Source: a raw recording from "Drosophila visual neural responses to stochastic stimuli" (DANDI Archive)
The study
The authors alter ion channel expression in single cell types of the fly's motion-detection circuit and ask how the timing of excitatory and inhibitory inputs to the direction-selective T4 and T5 cells relates to the speed tuning of motion detection.

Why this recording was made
It is one of many, from manipulated and control flies, made to measure neural responses to visual stimuli; this excerpt was not chosen for any event. It shows the optic lobe of a living female fly. Mi1 neurons, which excite T4, carry the voltage indicator ArcLight (dims slightly on depolarisation), with the bacterial sodium channel NaChBac expressed in Mi1. One panel: grey is ArcLight fluorescence. The stimulus during the clip is not stored. The clip is about 60 s from late in the session (raw frames 6917-7696 of 8498), 4 raw frames averaged per frame, about 0.31 s apart if the stated 13 Hz is right (another header says 3 Hz). Light smoothing, fixed contrast, gamma 0.8, enlarged 2x; scale not recorded; orientation may be rotated or mirrored. Frames appear already motion-corrected, which can leave black margins and jumps; bleaching is not corrected. Voltage signals may be too small to see; horizontal stripes or uniform flicker are probably stray stimulus light.

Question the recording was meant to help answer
How does the membrane voltage of Mi1 neurons expressing NaChBac change over time during visual stimulation, compared with control flies?

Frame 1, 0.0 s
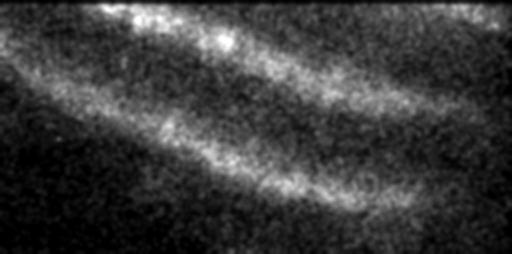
Mi1 neurons are columnar cells of the fly's medulla, repeated once per point in visual space, and their stacked arbors probably form the two oblique bands seen here. In other work, each Mi1 branches in layers M1, M5 and M9/10, with a thin neurite linking them. The third patch at the far corner, and the near-darkness beyond the opposite band, would fit M1, M5 and M9/10 in sequence, though the layers are not marked. The brighter clumps within the bands may be individual columns' arbors or uneven ArcLight expression; single cells cannot be separated.

Normally, light hyperpolarises L1, which relieves its glutamatergic inhibition of Mi1. Mi1 then depolarises in a graded way and releases acetylcholine onto T4 dendrites in M10, supplying fast excitation to the ON motion detector. NaChBac, a voltage-gated sodium channel that inactivates slowly, could amplify or prolong Mi1 depolarisations and so shift the timing of T4's excitation relative to its inhibition. The direction is not guaranteed: in fly Kenyon cells the same channel suppressed spiking and reduced excitability [PMC12487611].

At this moment the arbors are intact and labelled well above the tissue between them. ArcLight dims with depolarisation, but brightness also depends on expression and focus, so one frame cannot tell whether Mi1 is resting, depolarised or already altered by NaChBac.

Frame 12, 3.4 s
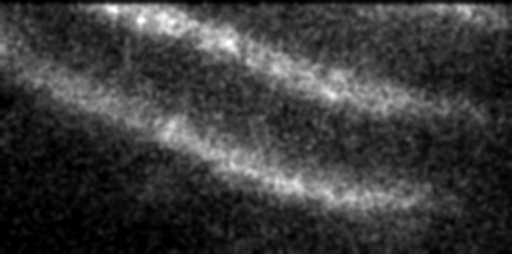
The Mi1 population shows no sustained or band-wide voltage change over these 3.4 s. The fine grain within both arbor layers changes from frame to frame without a consistent direction, as expected from photon noise. The brightest clump in one layer and a weaker one in the opposite layer keep their places throughout, so they more likely reflect dense arbors or strong ArcLight expression than passing activity. A faint streak reaching from the brighter layer into the dim tissue recurs in several frames and may be part of a linking neurite.

This does not mean Mi1 is silent. In other work, its graded responses to brief light changes last a fraction of a second and alter ArcLight by only a few percent; averaging over about 0.3 s would blunt them further. Neighbouring columns can also see different contrasts and respond out of step. A large, seconds-long depolarisation beginning here and shared across columns seems unlikely, but smaller NaChBac-prolonged responses, or a steady shift already present, remain possible.

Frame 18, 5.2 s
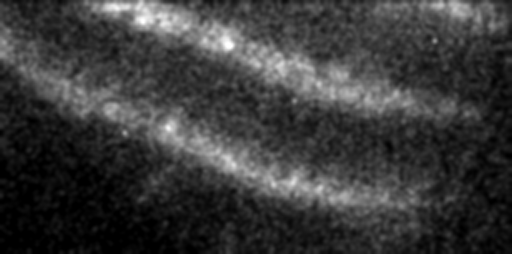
The Mi1 population holds steady from 3.4 s until just before the last frame, when both main arbor layers dim together: at 5.2 s M5 is about 3% and the presumed M9/10 layer about 6% below their usual level, against a normal frame-to-frame scatter of about 2%. ArcLight dims on depolarisation, so a response shared across columns could begin like this. The strongest clumps hold their places.

A small brain movement offers another cause. In the same frame the patch tentatively assigned to M1 reaches further into view. Depolarisation would dim ArcLight where it sits, not bring more of a layer into view, so the tissue has moved and the imaged section may have shifted with it, which alone could lower the signal. A small ring-like detail also appears in the presumed M9/10 layer and is probably noise.

A faint patch beyond the M9/10 layer recurs throughout. Mi1 axons should end in M9/10, so this is probably out-of-focus arbor, autofluorescence or weak expression in another cell; it slightly weakens the layer assignment without overturning it.

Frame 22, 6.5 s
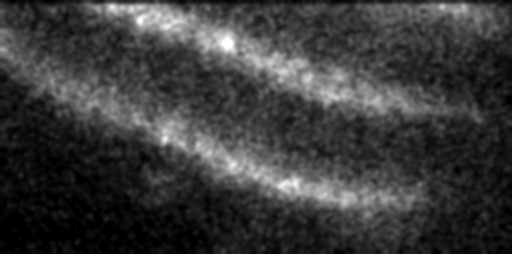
Both main Mi1 arbor layers are dimmer together from 5.2 to 6.2 s, by 4 to 5% on average and about 7% at the low point at 5.8 s, and are back at their usual brightness by 6.5 s. Graded voltage probably spreads along each Mi1 neurite, so a depolarisation shared across columns should dim both layers in just this way, and NaChBac could make it last about a second.

The brain moves in the same frames, however. The presumed M1 patch reaches further into view from 5.2 to 6.2 s and is trimmed again beside a thin dark margin at 6.5 s, as the layers recover. The fine structure of the arbors also loses contrast by about 9%, roughly twice the fall in their average brightness. Depolarisation shared across columns should scale both alike, so a brief slip of focus or blurring during movement explains the dimming better. A voltage change that accompanied the fly's movement cannot be excluded.

Spots in the presumed M9/10 layer brighten and fade between neighbouring frames without a match across M5, which fits photon noise, and the ring-like detail was gone by 5.5 s. The strongest M5 clump keeps its place, and the faint patch beyond M9/10 persists, as expected for a fixed source.

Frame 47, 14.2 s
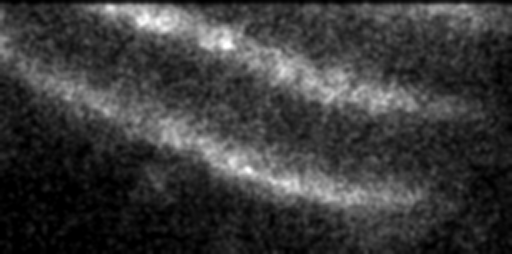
The Mi1 population holds a steady average voltage signal through these nearly 8 s, with no progressive dimming or brightening in either main arbor layer. The strongest M5 clump stays in place. In presumed M9/10, the brightest spot at 6.5 s weakens and another nearby stands out at 14.2 s, but the frames between show only irregular flicker, so this is not evidence of depolarisation moving between columns. A slight brain movement near 8.6 s leaves both layers at about their usual brightness. Movement therefore does not always dim them, which leaves some doubt about the cause of the earlier dip.

The longer window bears on NaChBac. In some other neurons, this channel drives plateau-like depolarisations lasting more than 100 ms [PMC12487611]. A large plateau shared across Mi1 columns would probably have dimmed both layers together. A shared dip of about 4% lasting a little over a second would stand out here, and none appears. Smaller or shorter responses could still be hidden, and unsynchronised columns could cancel in the layer-wide view. A constant shift in resting voltage would also look steady, so the channel's effect remains undetermined without stimulus-aligned averaging and control flies.

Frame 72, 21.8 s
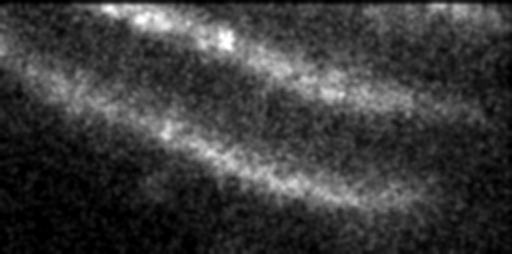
Mi1 voltage again shows no lasting change that these frames can resolve. Both arbor layers keep their brightness from 14.2 to 21.8 s, and the strong M5 clumps flicker without moving. The M9/10 spot that stood out at 14.2 s has faded by 15.4 s with no matching dimming in M5, which supports noise over a local depolarisation.

Not all the M9/10 texture is noise, however. Another spot farther along this layer recurs at one place from 15.4 to 21.8 s, so it is probably a dense or strongly labelled Mi1 terminal. Faint strands between the layers also reappear at 21.8 s and could be linking neurites, but they barely exceed the grain.

Without bleaching correction, steady ArcLight suggests that bleaching is slow this late in the session, though a slow voltage drift could offset it. Any NaChBac effect on response timing remains hidden without stimulus alignment.

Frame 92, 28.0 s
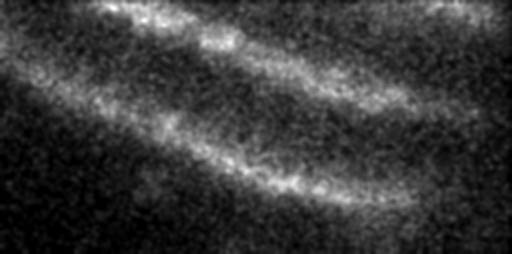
Mi1 shows no sustained voltage change from 21.8 to 27.7 s, but M5 is about 8% dimmer than usual at 28.0 s, while presumed M9/10 is only 1 to 2% lower. A depolarisation spreading through the same cells should dim both layers. The presumed M1 patch also reaches further into view in that frame, so the brain has probably moved and carried part of M5 out of focus. A similar displacement at 24.0 to 24.6 s comes with a slight dimming, about 2% across the layers and within their scatter. The strongest M5 clump looks broader at 28.0 s and is about 15% weaker, which blurring or a shifted section could produce.

The lasting M9/10 spot noted earlier remains in place while its fine shape varies, and a second region farther along that layer is repeatedly bright. Both probably mark dense or strongly labelled Mi1 terminals. Ring-like details appear in M5 at 24.0 s and at the lasting M9/10 spot at 27.1 s, but neither persists clearly, which favours noise over real arbor structure.

A weak haze also recurs beyond the tapering end of M9/10, probably out-of-focus label or autofluorescence. No NaChBac plateau lasting several seconds is apparent; brief or unsynchronised responses remain untested.

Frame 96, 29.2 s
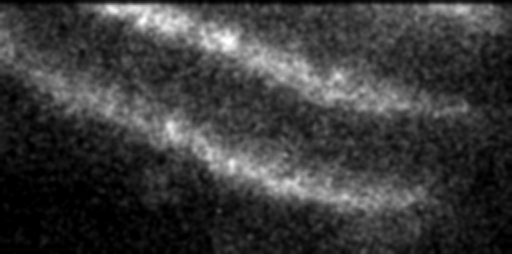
Both main Mi1 arbor layers are dimmer than usual for most of these 1.2 s. M5 recovers step by step from about 8% below its usual level at 28.0 s, while presumed M9/10 sits 3 to 4% low from 28.3 to 28.9 s; both are back to normal at 29.2 s. This is roughly the size and duration that a NaChBac-prolonged depolarisation shared across columns might have.

As in the dip at 5.2 to 6.2 s, though, it comes with a brain movement. The presumed M1 patch reaches further into view from 28.0 to 28.9 s and is trimmed by the dark margin again at 29.2 s, just as the layers recover. Fine arbor structure again loses more contrast than the layers lose brightness, about 6% against 4%. A second match in timing makes a slip of focus or motion blur the likelier cause, although a voltage change tied to the fly's own movement would look similar.

The strongest M5 clump, broad at 28.0 s, is sharply peaked again from 28.6 s. The lasting M9/10 spot and the thin end of M5 look crisper at 29.2 s, which could be focus returning or noise. None of this shows voltage on its own, and small or unsynchronised NaChBac-prolonged responses could still be hidden.

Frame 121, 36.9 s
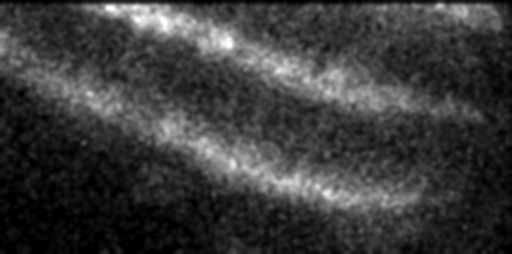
Mi1 shows no lasting voltage change from 29.2 to 36.9 s, and both arbor layers hold their level apart from a slight shared dimming of about 3% at 35.7 to 36.0 s. The presumed M1 patch reaches a little further into view in those frames, so this again coincides with a brain movement and is weak evidence of voltage. Similar displacements between 29.5 and 30.5 s leave the layers nearly unchanged. There is still no sign of a large NaChBac plateau shared across columns in a still brain.

The lasting M9/10 spot looks softer at 36.9 s, but it had already broadened by 30.5 s and sharpened again around 34.5 s, with no matching dimming in M5. That is flicker at a fixed, well-labelled terminal rather than depolarisation. The strong M5 clump also stays put; at 33.2 s it briefly shows a smaller neighbour, perhaps a second dense arbor that is usually blurred into it.

The crisp thin end of M5 seen at 29.2 s is already diffuse at 30.5 s, so noise or a passing movement explains it better than a lasting change of section. The dark margin beside M1 comes and goes, probably from small, reversible brain movements in the living fly.

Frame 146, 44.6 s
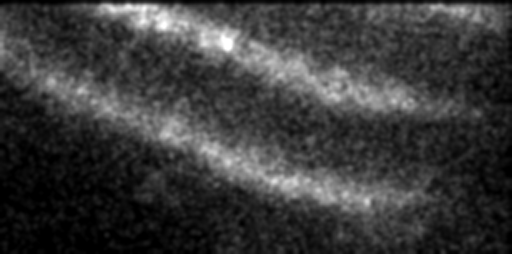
Mi1 voltage still shows no change above noise from 36.9 to 44.6 s, and both arbor layers hold their overall level. The strong M5 clump is more sharply peaked at 44.6 s. Because ArcLight brightens on hyperpolarisation, this could in principle be a local voltage change, but the clump was similarly bright at 40.6 s and weaker at 42.2 s.

A persistent M9/10 patch lies roughly across the medulla from this clump, so the two might be arbors of the same strongly labelled column or columns, though no neurite can be traced between them. That patch peaks at 43.4 s and is diffuse again at 44.6 s, just as M5 sharpens. Voltage shared along one Mi1 should usually change both arbors in the same direction, so independent noise fits better. Other bright points in M9/10, such as those at 39.4 and 44.6 s, are equally isolated.

Small or brief NaChBac-altered responses therefore remain unresolved.

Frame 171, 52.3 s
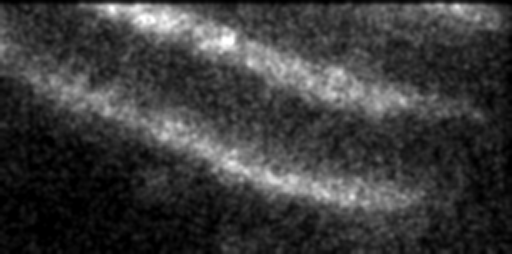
Mi1 neurons show no voltage change above noise from 44.6 to 52.3 s, and neither main arbor layer dims or brightens as a whole. The strong M5 clump is less sharply peaked around 47.1 s and stands out again by 49.8 s, while the lasting M9/10 patch across from it is clear at 45.8 s and more diffuse by 52.3 s. Their variations do not follow each other, so this pair still gives no sign of voltage shared along a column.

The isolated M9/10 point near the tapering end at 44.6 s is gone by 45.8 s, and other points appear at different places later, as noise would produce. By contrast, a broader M5 patch toward that layer's thin end recurs despite its changing grain, so it probably reflects dense or well-labelled Mi1 arbors.

A large, several-second NaChBac plateau shared by these columns remains unlikely. Altered response timing would need stimulus-aligned averages to reveal it.

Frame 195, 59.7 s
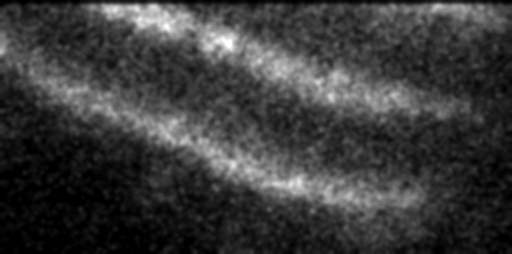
Mi1 neurons reach the end of the clip with no lasting voltage change, and both main arbor layers keep their overall level from 52.3 to 59.7 s. A dimming of about 2% at 57.2 to 57.5 s again comes with the presumed M1 patch reaching further into view, so movement is a sufficient cause and the dip is barely above scatter. The strong M5 clump and the M9/10 patch across from it are both distinct at 58.5 s, as voltage shared along a column could produce, but by 59.7 s the patch is diffuse while the clump stays bright. One such match is no more than chance would give. A bright M5 point at 56.0 s is absent from the samples on either side, which again suggests noise.

The haze beyond the tapering end of M9/10 persists without a change larger than its own scatter, as expected for a fixed source such as out-of-focus label.

Over the minute, no several-second NaChBac plateau shared across columns appears. The two clearest shared dips, near 5.8 and 28.3 s, each lasted about a second and fell together with brain movements, so they cannot be credited to voltage. Whether the channel prolongs Mi1's brief responses, or has already shifted its resting voltage, cannot be judged without stimulus alignment and control flies.

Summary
Mi1 neurons relay light increments through the medulla. In other work, they depolarise in a graded way when L1's glutamatergic inhibition is relieved, then excite T4 dendrites in M10 with acetylcholine. NaChBac, a slowly inactivating sodium channel, could amplify or prolong those depolarisations, which ArcLight would report as dimming, although in fly Kenyon cells it lowered excitability [PMC12487611].

From 0.0 to 59.7 s, both main Mi1 arbor layers, probably M5 and M9/10, stay intact and end at the brightness they began with. Twice they dim together by about 4 to 5% for about a second, at 5.2 to 6.2 s and 28.0 to 28.9 s, then recover. In both cases the presumed M1 patch moves further into view at the same time, and fine arbor structure loses more contrast than the layers lose brightness. Brain movement with a slip of focus or blur is therefore the likelier cause, though a voltage change during the movement is possible. Frames without such displacement show no shared dimming beyond noise. The strongest M5 clump flickers in place without a consistent match across M9/10. Small, brief or unsynchronised responses could be hidden. Times assume 13 Hz; at 3 Hz the clip would be about four times longer.

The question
This movie does not answer the question. Both Mi1 layers drift by only about 1% over the minute, which argues against a large, sustained change in average voltage, though a slow drift could be offset by bleaching. When the brain is still, a shared dip of about 4% lasting a little over a second would have stood out, and none did; the two dips of that size, near 5.8 and 28.3 s, coincide with movement and so cannot be read as NaChBac plateaus. Layer-wide fluctuations as large or larger occur in control flies of the same dataset, so their size alone is not a sign of the channel. The movie cannot show whether NaChBac prolongs individual responses, because frame averaging blunts fast signals and the stimulus times are missing. A resting voltage shifted before the clip would look just as steady. Measuring the effect needs stimulus-aligned ArcLight traces from single columns, with displaced frames removed, compared with control flies.

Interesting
1. Some M5 sites stay brighter than their neighbours throughout. Mi1 columns may differ in arbor density or ArcLight expression, and possibly in NaChBac level. Persistence is fairly certain; the cause is not. Sparse labelling with a structural marker and tagged NaChBac, compared with each column's response, would test this.

2. Tissue between M5 and M9/10 stays brighter than most tissue beyond M9/10. Averaged over the minute, it contains thin strands crossing between the layers, in the same places in both halves of the clip. They are probably Mi1's linking neurites, along with out-of-focus arbors, and I am fairly confident of this. A high-resolution stack, with single Mi1 cells labelled, would confirm it; local ArcLight responses could then test how voltage spreads between arbors.

3. A weak haze recurs beyond M9/10, where Mi1 axons should end. It could be out-of-focus label, autofluorescence or expression in another cell type, which would matter if that cell also carries NaChBac. I am confident it recurs but unsure of its source. Unlabelled flies and driver-line anatomy would help separate these.

